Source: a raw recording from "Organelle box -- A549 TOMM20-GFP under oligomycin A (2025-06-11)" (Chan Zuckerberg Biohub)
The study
Live, uninfected A549 human lung adenocarcinoma cells, endogenously GFP-tagged at TOMM20 (mitochondrial outer membrane), were given oligomycin A (0.5 or 5 µM), which blocks mitochondrial ATP synthase, or the vehicle DMSO, 3 h or 21 h before the first frame. They were imaged in 3D on a spinning-disk confocal.

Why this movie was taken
It is one of nine fields of well 05 (0.5 µM, 3 h before the first frame), part of a collection comparing dose and time; nobody chose it for what it shows. Top left: TOMM20-GFP. Top right: brightfield, one plane. Bottom left: nuclear stain. Bottom right: merge, GFP green and nuclei magenta. There are only 3 frames, at 3, 4 and 5 h after treatment; 0.349 µm per pixel. Cells can move, divide or detach unseen between frames. GFP is a maximum projection that may miss part of the cells' depth. Fluorescence is reduced in size, with gamma 0.7 and fixed contrast; the brightest parts can saturate. Bleaching, drift and focus are uncorrected. Fields of one well may overlap and are not independent replicates.

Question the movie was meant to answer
Do the mitochondria, nuclei or cells change between 3 and 5 h after 0.5 µM oligomycin A, and if so, how?

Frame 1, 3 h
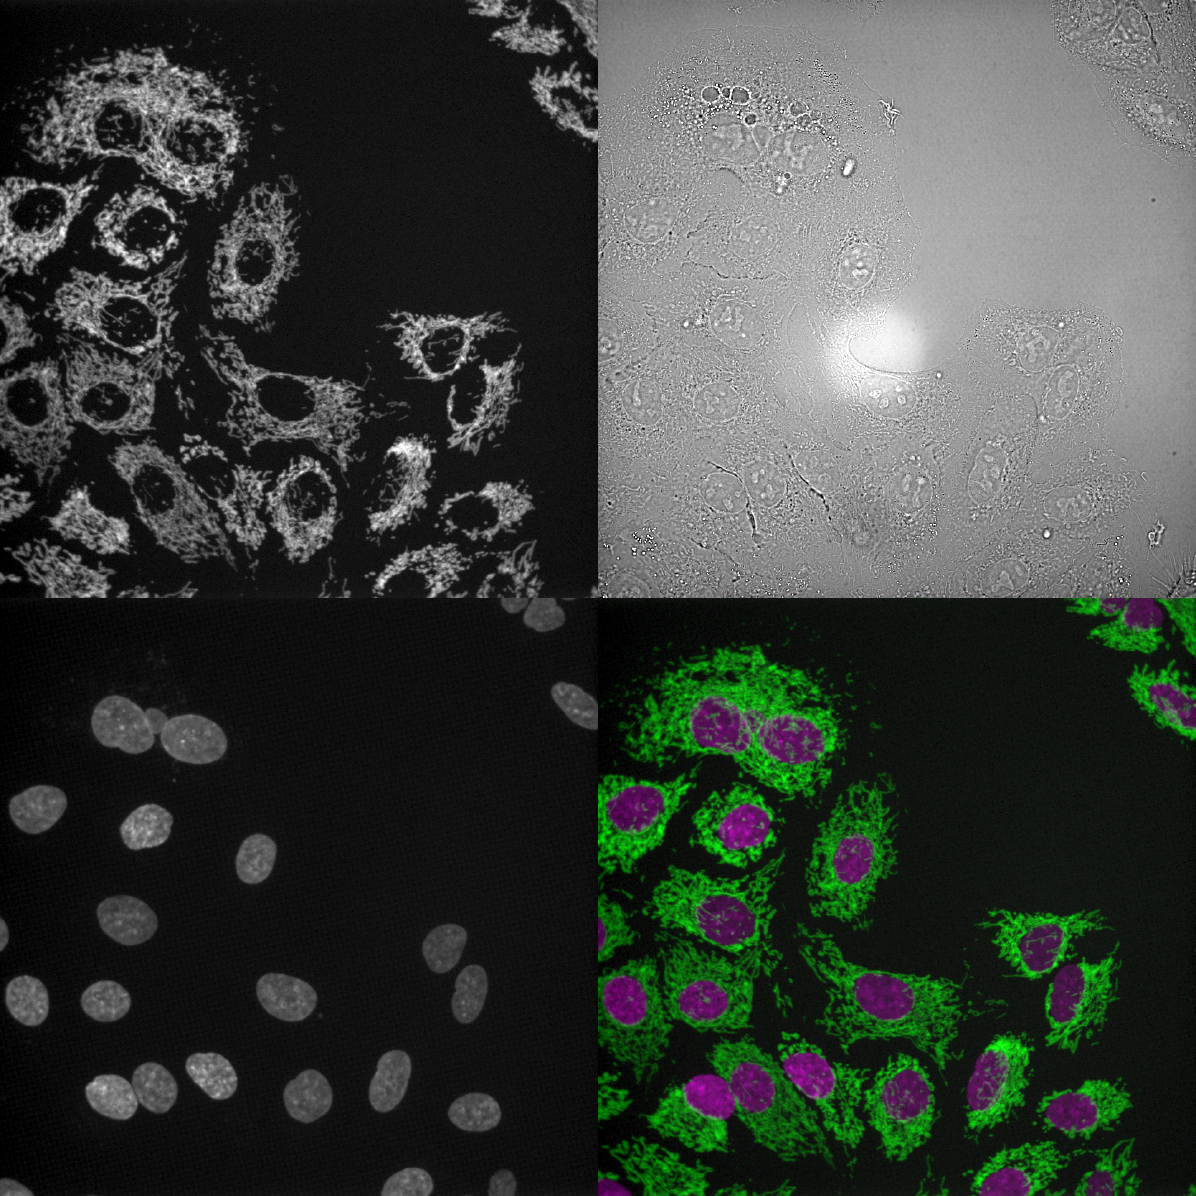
These A549 cells carry their mitochondria as a dynamic network that motors move along microtubules and that fusion and fission constantly remodel. TOMM20-GFP marks the outer membrane, so it reports mitochondrial shape and position, not membrane potential or ATP output. Normally, protons pumped by the respiratory chain return through ATP synthase and drive ATP production. Oligomycin blocks that return path, which in other cells slows respiration, tends to raise membrane potential and shifts ATP supply toward glycolysis. Sustained stress can also cut the fusion protein OPA1 and favour fission. The movie tests whether such stress reshapes mitochondria, nuclei or cells.

After 3 h of drug, most cells still maintain long, branched mitochondria that surround the nucleus and reach into the flat cytoplasm. Networks differ between neighbours: some cells hold shorter, denser mitochondria close to the nucleus, which could be early fragmentation, ordinary variation or cell thickness. The cells remain spread and attached beside open substrate, and their smooth, oval nuclei show neither apoptotic condensation nor mitotic chromosomes. One large, apparently binucleate cell has a small nuclear body between its two nuclei, probably a micronucleus from an earlier faulty division, and vacuoles nearby. Without a pre-drug frame, none of these features can be assigned to oligomycin.

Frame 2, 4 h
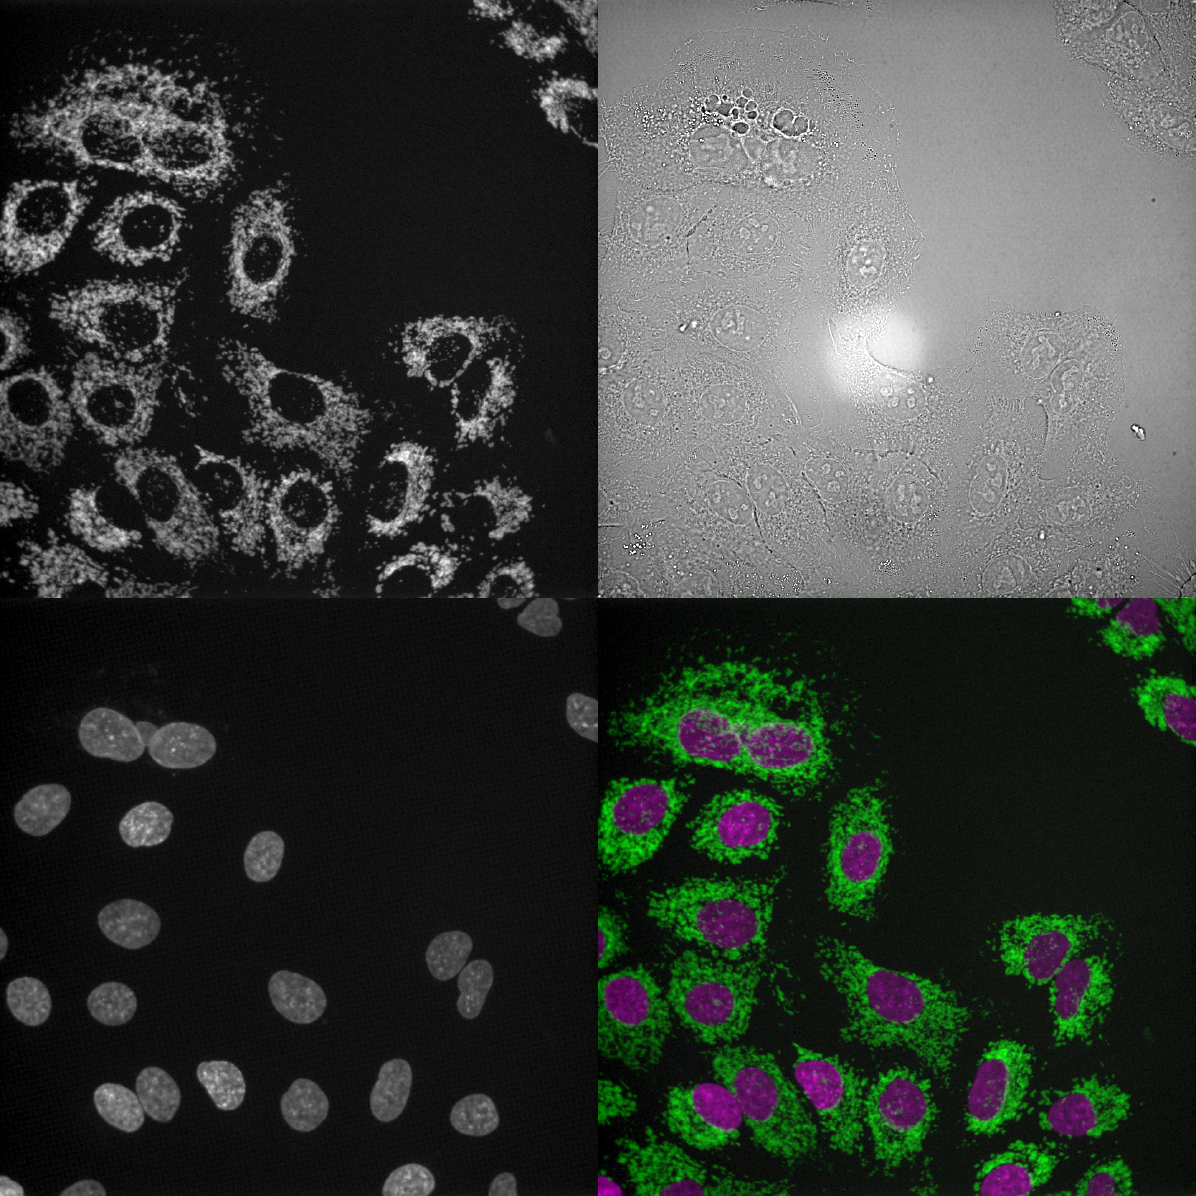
Between 3 and 4 h the cells' mitochondrial networks fragment: the long, branched TOMM20-marked tubules become short rods and dots in nearly every cell, and even the threads over the nuclei become separate puncta. Connected stretches shorten by about a third, while image sharpness holds, so focus does not explain the cuts. Fission now evidently outpaces fusion. DRP1-driven fission and loss of OPA1-dependent fusion are plausible routes, but neither is measured. In other cells oligomycin alone fragments the network, by about 6 h in fibroblasts (PMC11089353), yet it triggers OPA1 cleavage in RPE1 cells relying on respiration, not in glycolytic ones (PMC4021475).

The fragments still surround the nucleus and extend into the cytoplasm, so the organelles have not collapsed inward. The nuclei keep their size and smooth outlines, and the cells remain attached and spread, arguing against widespread death. The binucleate cell keeps its small nuclear body, while its vacuoles regroup and some look larger.

Oligomycin is not the whole cause. In a matched vehicle field mitochondria also shorten over this hour, though less, and cells 21 h into the same dose start networked and shorten in their first hour of imaging. Light or shared handling stress, perhaps worsened by the drug, fits better than drug time alone.

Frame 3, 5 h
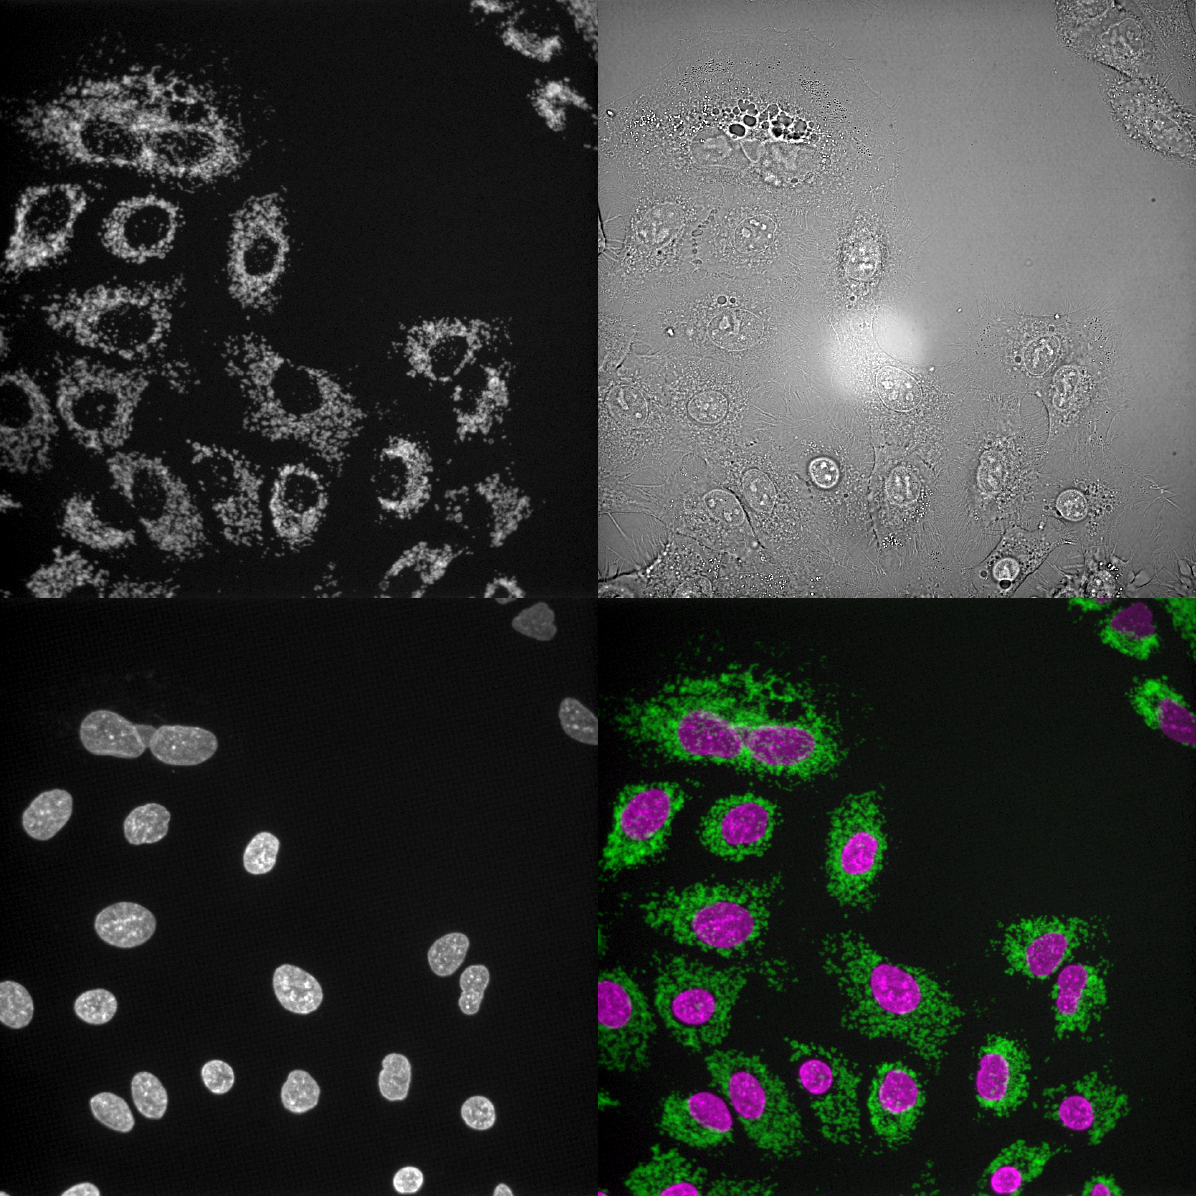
The cells move from mitochondrial fragmentation into wider injury. Nearly every nucleus contracts, typically by about a quarter in area, and its DNA stain becomes about two and a half times brighter; the hardest hit become small and round at about half to three-fifths of their 4 h area, while notches appear or deepen in a few others. Condensing chromatin and water loss could explain part of this, but total stain per nucleus also rises, even in nuclei that shrink little, so dye uptake or dye binding probably rises too, perhaps through leakier membranes or weaker ATP-driven export. No nucleus has broken into apoptotic fragments, so these look like early pyknosis, with the death pathway unknown.

TOMM20-marked mitochondria are now mostly dots, sparser and dimmer in many cells; a few are hollow rings, suggesting swelling, and bleaching could contribute to the dimming. Several cells look granular around sharply outlined nuclei, and thin fibres suggest retracting edges. The binucleate cell gains vacuoles, and dark vacuoles also appear in other cells, beside some condensed nuclei. Its own nuclei shrink only about a tenth, so injury is uneven.

Vehicle-treated cells in a matched field also show brighter, shrinking nuclei, rounding and dimmer mitochondria over this hour. The injury therefore cannot be credited to oligomycin-driven energy failure; light damage, especially with DNA dye, or another stress shared between wells is at least part of the cause.

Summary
A549 cells keep mitochondria as a network balanced by fusion and fission. Oligomycin blocks proton return through ATP synthase, which in other cells slows respiration and shifts ATP supply toward glycolysis. At 3 h most cells hold long, branched TOMM20-marked tubules, smooth oval nuclei and spread bodies, much like vehicle cells at that time. By 4 h nearly every network has become short rods and dots, still distributed around the nucleus, while the nuclei look almost unchanged. Fission therefore seems to outpace fusion; OPA1 cleavage and DRP1 activity are possible routes, neither measured here. By 5 h the mitochondria are mostly dots, a few hollow rings, sparser and dimmer in many cells. Nearly all nuclei have contracted, typically by about a quarter, and stain about two and a half times more brightly; some are small and round, and several cells look granular with apparently retracting edges. The binucleate cell gains vacuoles but its nuclei shrink only about a tenth. The order, mitochondria first and nuclei second, is clear, but vehicle cells take a similar course, so it does not show that oligomycin-driven energy failure is the cause.

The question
Yes, all three change. Mitochondria fragment between 3 and 4 h and stay fragmented at 5 h. Nuclei shrink and brighten, and cells become granular or partly retract, mainly between 4 and 5 h. Because the nuclei change outline as well as brightness, focus or bleaching cannot explain it all. Oligomycin cannot be named as the sole cause. In a matched DMSO field mitochondria also shorten, less strongly, and by 5 h many nuclei shrink and brighten and cells round up. A field 21 h into 0.5 µM starts networked, then fragments and gains bright, smaller nuclei over its own two hours of imaging, so the changes follow the imaging session more closely than time in drug. Light damage to dye-loaded cells, or a stress shared across the plate, is therefore likely. Oligomycin may still add to it: mitochondria shorten more in the 0.5 µM fields checked than in the DMSO fields, and at 5 µM they are already short at 3 h. With only one or two fields per condition, that is provisional. Separate fields imaged only once, at 3, 4 and 5 h, with drug and with DMSO, would separate drug from imaging.

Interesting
1. Nuclear injury is uneven although fragmentation is nearly universal. Some cells have small, round nuclei while neighbours keep oval ones, so fragmentation does not by itself set nuclear fate. Glycolytic reserve, cell-cycle stage or dye load might. The difference is clear, its cause unknown. ATP and cell-cycle reporters, with a membrane-impermeant dye and a caspase sensor, would test this.

2. The binucleate cell appears to gain vacuoles at each frame, and dark vacuoles appear in a few other cells by 5 h. They could be swollen endolysosomes, macropinosomes or lipid droplets. The gain is fairly certain but rests on one brightfield plane, and some vehicle cells carry large vacuoles too, so having them does not indicate the drug. LAMP1, dextran and BODIPY labelling would identify them.

3. That cell's small nuclear body, about a third as wide as either nucleus is long, stays between its nuclei throughout. It may be a large micronucleus or part of a chromatin bridge; I am moderately sure it is chromatin, not which. Lamin and centromere staining with 3D imaging would distinguish them, and untreated wells would show whether such cells predate the drug.

